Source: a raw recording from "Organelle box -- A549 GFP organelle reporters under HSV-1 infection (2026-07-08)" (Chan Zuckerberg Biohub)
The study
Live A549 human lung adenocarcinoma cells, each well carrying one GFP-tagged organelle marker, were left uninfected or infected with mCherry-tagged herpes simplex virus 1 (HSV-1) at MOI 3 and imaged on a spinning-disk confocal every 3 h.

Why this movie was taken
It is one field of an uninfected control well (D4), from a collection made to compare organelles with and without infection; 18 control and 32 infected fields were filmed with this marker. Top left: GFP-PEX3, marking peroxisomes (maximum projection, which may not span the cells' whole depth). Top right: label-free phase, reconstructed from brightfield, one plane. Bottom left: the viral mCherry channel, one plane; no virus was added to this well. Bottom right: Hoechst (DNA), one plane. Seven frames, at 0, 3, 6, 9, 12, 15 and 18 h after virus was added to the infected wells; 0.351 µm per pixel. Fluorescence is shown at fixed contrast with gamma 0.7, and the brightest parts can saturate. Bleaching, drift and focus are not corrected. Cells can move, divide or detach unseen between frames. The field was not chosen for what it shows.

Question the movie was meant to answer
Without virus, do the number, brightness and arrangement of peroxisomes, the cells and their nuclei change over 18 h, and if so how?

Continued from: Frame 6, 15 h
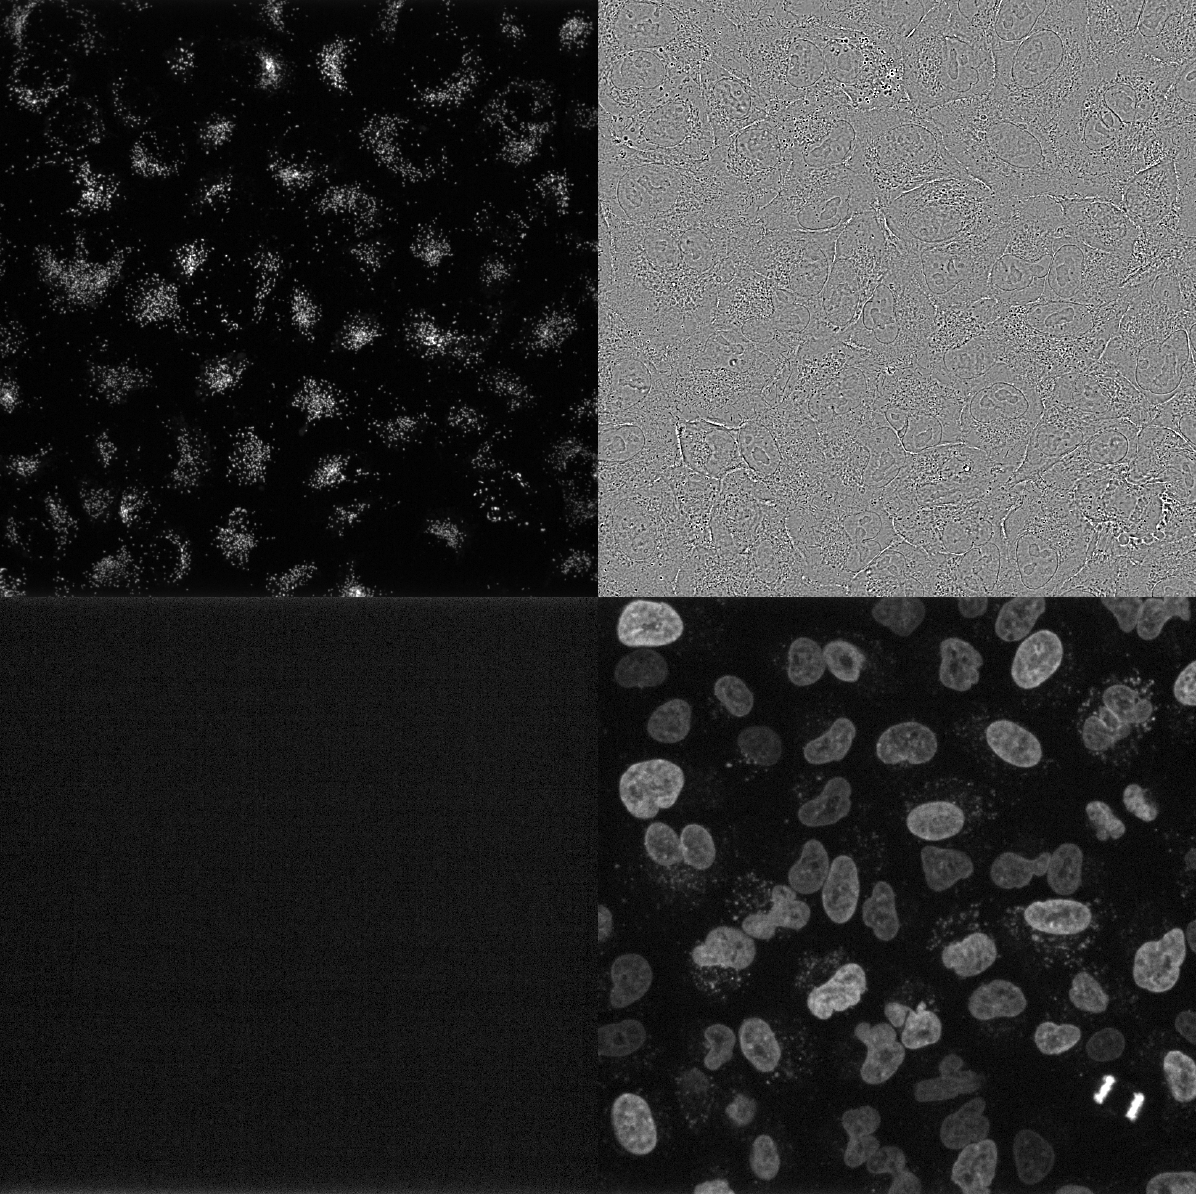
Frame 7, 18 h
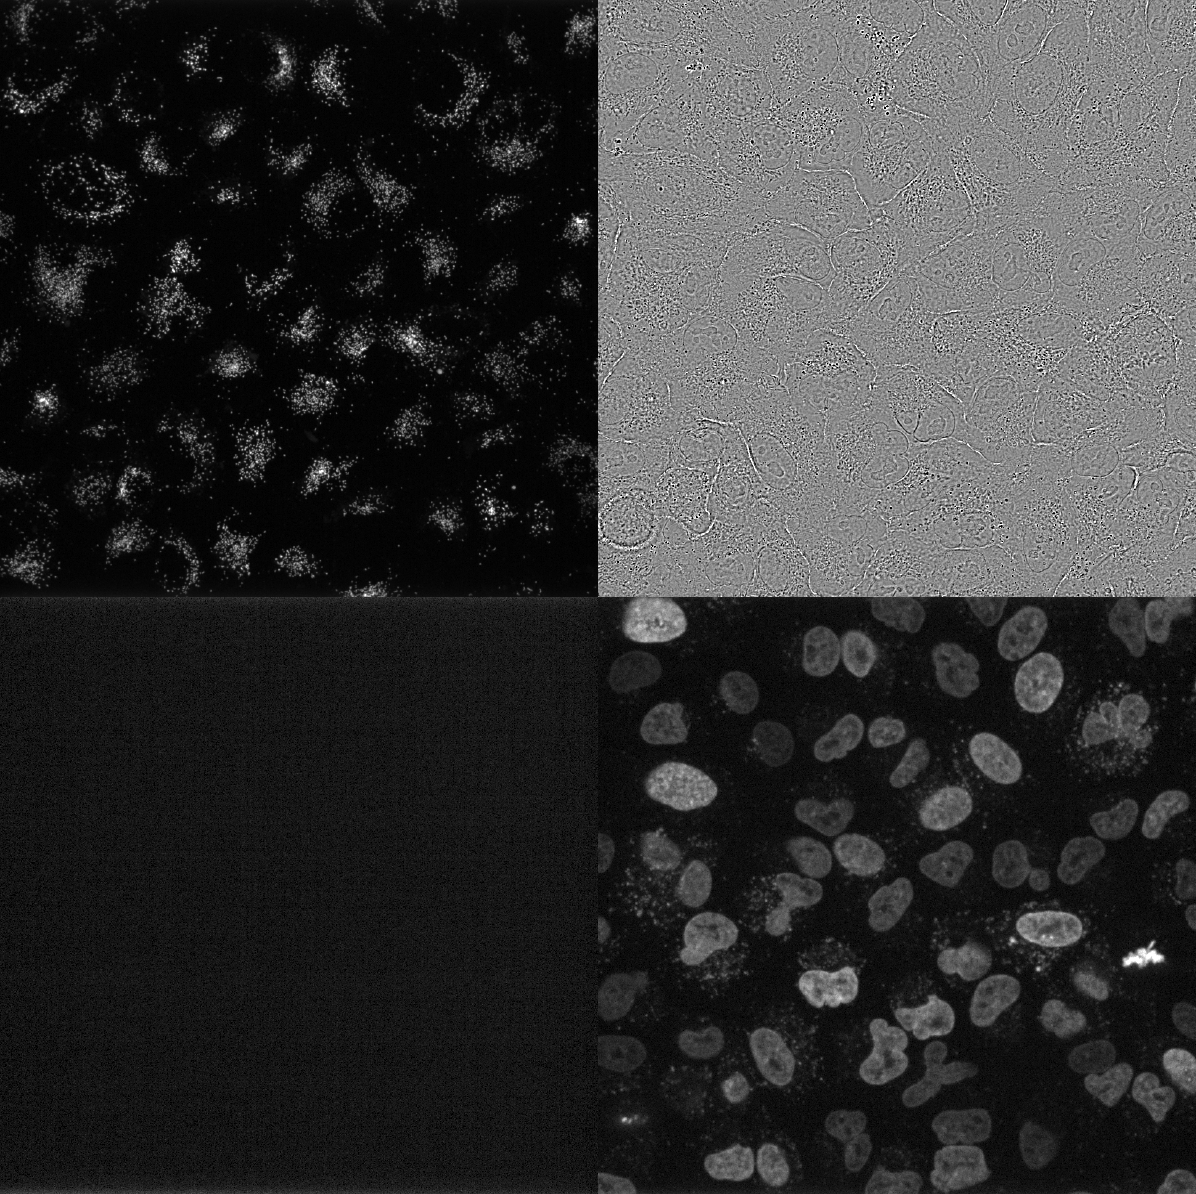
The culture is still cycling at 18 h, and it now shows peroxisomes dispersing before the chromosomes fully condense. At the upper left, a large, smooth-edged nucleus has become coarsely speckled, probably late G2 or prophase. Its compact peroxisome cluster has opened into a ring of dots around the nucleus with almost the same total marker, so dispersal probably starts before nuclear envelope breakdown and full spindle assembly, perhaps as the microtubule array begins to reorganise.

The right-hand lobed nucleus has condensed into an irregular plate, probably prometaphase or metaphase, with scattered dots nearby. The lower-left cell has rounded up; only a sliver of bright chromatin lies in the Hoechst plane, so mitosis is likely but unproven. The 15 h anaphase has yielded two interphase nuclei; one daughter's peroxisomes are regrouping, while the other's remain sparse, with about a third as much marker. A small nuclear body beside one of a pair right of centre suggests missegregation.

Over 18 h without virus, peroxisomes repeatedly disperse and regroup. Total marker in the field stays nearly constant while nuclei become about 60% more numerous, so marker per nucleus falls by roughly a third, and the brightest clusters fade. mCherry stays at background.

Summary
A549 cells use microtubules to arrange their peroxisomes, and this healthy, cycling layer kept rearranging them as its cells moved and divided. From other work, interphase peroxisomes travel along microtubules (PMC6284566). Here most cells gather them beside the nucleus, probably around the microtubule-organising centre. At 0 h, two touching mitotic daughters both contained peroxisomes. By 3 h, neighbouring cells had spread over the central gaps. Mitotic cells scattered their organelles into discrete dots at 6 h (upper right), 9 h (lower centre) and 15 h (lower right). Both daughters received peroxisomes, but often unequally: in these three divisions about 70–80% of the visible marker lay with one daughter, and the imbalance was still there 3 h later. Other cells cluster peroxisomes at both spindle poles, which is proposed to share them equally (PMC2633614); that was not evident here. Daughters often regrouped them within about 3 h, as between 9 and 12 h, although some stayed sparse. Divisions clustered around 12 h but continued to 18 h, when one cell held an irregular chromosome plate. Interphase clusters also stretched into arcs, so division is not the only cause of rearrangement. mCherry stayed at background.

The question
The movie answers this partly. Cells and nuclei clearly increase: about 43 nuclei at 0 h become about 70 at 18 h, leaving a more crowded layer with many small daughter nuclei, although cells also cross the field edges. Peroxisome arrangement changes cell by cell, through dispersal in mitosis (6, 9, 15 h), regrouping (9, 12 h) and interphase stretching (6, 15 h), without one direction shared by all cells. Total marker in the field stays within about 5% of its starting value, so marker per nucleus falls by roughly a third, and the brightest clusters fade. Two other control fields show the same fading of bright spots and a smaller or similar fall per nucleus. Dilution by division and looser packing probably explain much of this; bleaching partly offset by new synthesis could contribute. Peroxisome number per cell is unresolved because clustered dots merge. These few fields cannot establish the full control range.

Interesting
1. The upper left cell opened its compact peroxisome cluster into a ring between 15 and 18 h, while its chromatin became only speckled and its total marker hardly changed. Dispersal may begin in prophase, before spindle assembly. Confidence is moderate, from one cell. Imaging every few minutes with labelled tubulin and a nuclear-envelope marker would test the order and how unequal shares arise.

2. One upper right cell probably holds two abutting, lobed nuclei and kept them for 18 h without visible division. It may be arrested after failed cytokinesis. A second cell near the left edge likewise appears to share one peroxisome patch between two nuclei throughout. I am fairly confident of their persistence, less so of arrest. A membrane label, p53/p21 staining and longer tracking would test this.

3. Many cells show faint Hoechst puncta outside the nucleus, about twice as many at 15 and 18 h as at 0 h, and other control fields show a similar rise. These could be lysosomal dye, mitochondrial DNA or mycoplasma; bleed-through from the marker is unlikely because they barely coincide with peroxisome dots. I am confident they exist, but not what they are. LysoTracker, DNA and mitochondrial staining, mycoplasma PCR and unstained controls would separate these.

